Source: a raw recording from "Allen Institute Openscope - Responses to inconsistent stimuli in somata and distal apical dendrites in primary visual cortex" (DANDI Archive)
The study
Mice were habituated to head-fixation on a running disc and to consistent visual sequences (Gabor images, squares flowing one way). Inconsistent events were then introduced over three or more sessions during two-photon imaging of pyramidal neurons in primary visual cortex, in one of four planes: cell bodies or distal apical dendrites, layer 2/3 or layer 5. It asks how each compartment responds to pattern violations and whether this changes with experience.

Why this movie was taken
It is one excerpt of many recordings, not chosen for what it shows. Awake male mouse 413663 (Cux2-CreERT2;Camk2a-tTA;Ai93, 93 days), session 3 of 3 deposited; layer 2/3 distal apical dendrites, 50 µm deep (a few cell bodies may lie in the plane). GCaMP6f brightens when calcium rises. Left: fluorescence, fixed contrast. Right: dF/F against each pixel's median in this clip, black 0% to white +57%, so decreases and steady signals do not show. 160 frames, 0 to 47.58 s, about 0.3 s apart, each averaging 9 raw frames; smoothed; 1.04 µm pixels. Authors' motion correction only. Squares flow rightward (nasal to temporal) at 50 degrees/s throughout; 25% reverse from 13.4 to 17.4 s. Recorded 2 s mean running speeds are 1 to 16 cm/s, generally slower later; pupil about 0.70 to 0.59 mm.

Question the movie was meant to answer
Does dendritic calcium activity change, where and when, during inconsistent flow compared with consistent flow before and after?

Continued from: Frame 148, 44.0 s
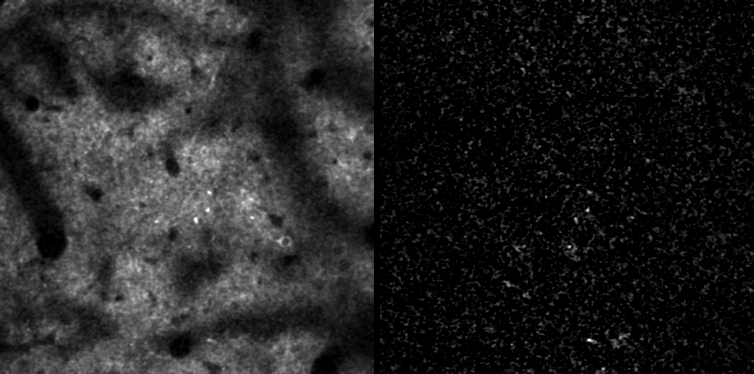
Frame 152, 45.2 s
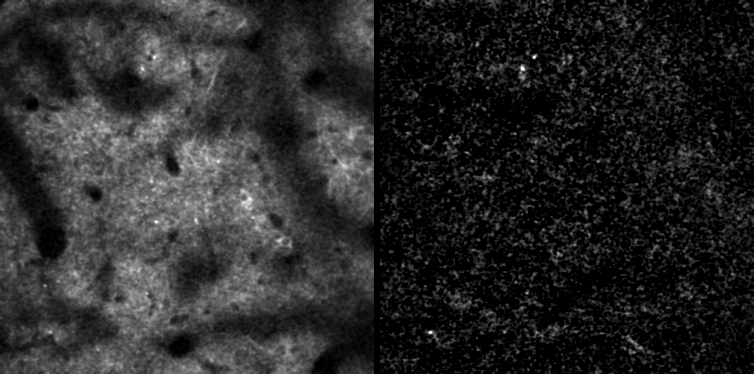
Separate tuft dendrites light in turn under consistent flow, about 27 to 28 s after the reversal ended. A short upright segment beside the small central vessel gap flashes at 44.3 s, bright even in raw fluorescence, and is weaker at the same site at 44.6 s, consistent with calcium entering during a spike and being cleared. It is the segment that fired at 20.3 s. By then a horizontal branch at the right edge, seen before at 28.4 s, has appeared. It holds its signal through 44.9 s, as curved upper-left pieces join, and all are gone by 45.2 s.

The diffuse rise from 44.6 s lies largely along the large right-hand vessel, which brightens by about 6% by 45.2 s while the neuropil gains under 3%. A narrowing or shift of the vessel's shadow is therefore more likely than neuropil calcium alone, and the mouse is almost standing still at this point. Two upper-field spots appear at 45.2 s, perhaps those of 35.3 s, while the probable cell body's ring shows no rise. No late violation response is evident.

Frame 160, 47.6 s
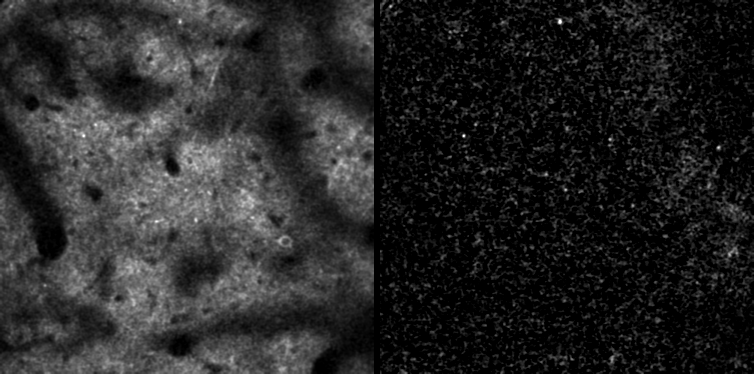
An upper-left dendrite gives a last brief transient before the tufts return to near silence, 28 to 30 s after the reversal ended. At 45.5 s a curved, forked piece brightens even in raw fluorescence, at the site of the fork that fired at 12.3 to 12.9 s. It is weaker there at 46.1 s and gone by 46.4 s, which suits calcium entering during a spike and being cleared within about a second. The right-edge node rises weakly at 45.8 to 46.1 s. After that only scattered puncta appear, at changing sites, probably briefly active spines or boutons.

The ring of the probable cell body shows no rise, so no somatic firing is seen. The diffuse rise at 47.3 to 47.6 s again lies mainly along the large right-hand vessel and the right edge, about 5% there while the neuropil stays at its median, so changed vessel shadowing is more likely than neuropil calcium.

Across the clip, tuft activity stays sparse and branch-specific. The widest neuropil rise came just before the reversal and faded during it, so no sustained response to the violation is visible. One trial cannot exclude a small one.

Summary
Layer 2/3 pyramidal neurons extend apical tufts into layer 1, where calcium can enter through synaptic NMDA receptors, local dendritic spikes or back-propagating action potentials. In this movie the tufts were mostly quiet (0.0, 10.5, 19.8 and 47.6 s), with brief activity in separate branches. Forks and their daughter branches often lit together, which suits spikes better than input to single spines; isolated puncta were probably spines or boutons.

The right-edge dendrite was the most active. It rose at 3.0 and 9.9 s, was raised with dips from 12.9 to 16.8 s, across the start of the reversal, then for almost 3 s from 20.3 to 23.0 s, and again at 32.9 and 35.3 s. A separate dendrite in the upper right corner, about 140 µm away, fired at 5.1 and 9.0 to 9.3 s. Other branches recurred at fixed sites tens of seconds apart, such as an upright branch (9.6, 11.1, 32.6, 37.7, 40.4 s) and the upper-left fork (12.3 to 13.2, 45.5 s). The busiest flares came with neuropil rises across the field, the largest about 7% between 11.7 and 12.6 s, so shared drive is likely. Branch signals typically fell to about a third within 0.3 s, just as in another recording of this mouse standing still, so calcium clearance and indicator decay can explain the abrupt losses. Lasting structure stayed stable, though small axial shifts cannot be excluded.

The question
The movie answers only partly. No sustained rise in tuft calcium is visible during the reversal (13.4 to 17.4 s). Activity was highest in the 2 s before it, about 10 bright pieces per frame, then fell to about 7 in its first 2 s and 2 in its last 2 s, against about 4 over all earlier frames. The neuropil, raised just before onset, also returned to its median. Scattered branches flare at 13.5 s and partly return at 14.1 and 14.7 s. The clearest event is the right-edge dendrite at 15.6 to 16.5 s, probably real calcium entry. Yet it was equally bright at 12.9 s, before the reversal, and brighter at 22.1 s, after it, so selectivity for the violation is not shown. Return to consistent flow brings no clear offset response; the next flare comes at 20.3 s. With one reversal, a decline already under way at onset, and varying running and pupil size, a small or branch-specific response cannot be excluded.

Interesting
1. One dendrite dominates. The right-edge node and its arms activate repeatedly, once for almost three seconds, while most branches stay quiet. Its thin arms lose signal before the node. Its neuron may fire in bursts, or follow running or a visual feature. I am confident that it recurs, but not of the cause. Imaging soma and tuft together over many trials, with running as a regressor, would test this.

2. Branches activate as units. A node and its arms, or a fork and its daughters, often rise together, suggesting back-propagating or regenerative dendritic spikes. In layer 5 tufts of the same area, transients are likewise widespread and highly correlated across branches (PMC6974354). My confidence is moderate. Axial shifts of several micrometres can occur in running mice (PMC7318612), so fast volumetric imaging with a calcium-insensitive red label would help, and somatic recording would separate the spike types.

3. Fluorescence rises along the large right-hand vessel late on, by about 5% (44.9 to 46.1 and 47.3 to 47.6 s), with little neuropil change. The vessel may have narrowed as the mouse slowed and its pupil shrank, casting less shadow; in other work locomotion dilates cortical arteries (PMC7556878). Running partly resumes after 46 s, so my confidence is low. A plasma dye to measure vessel diameter, alongside pupil and running records, would decide.

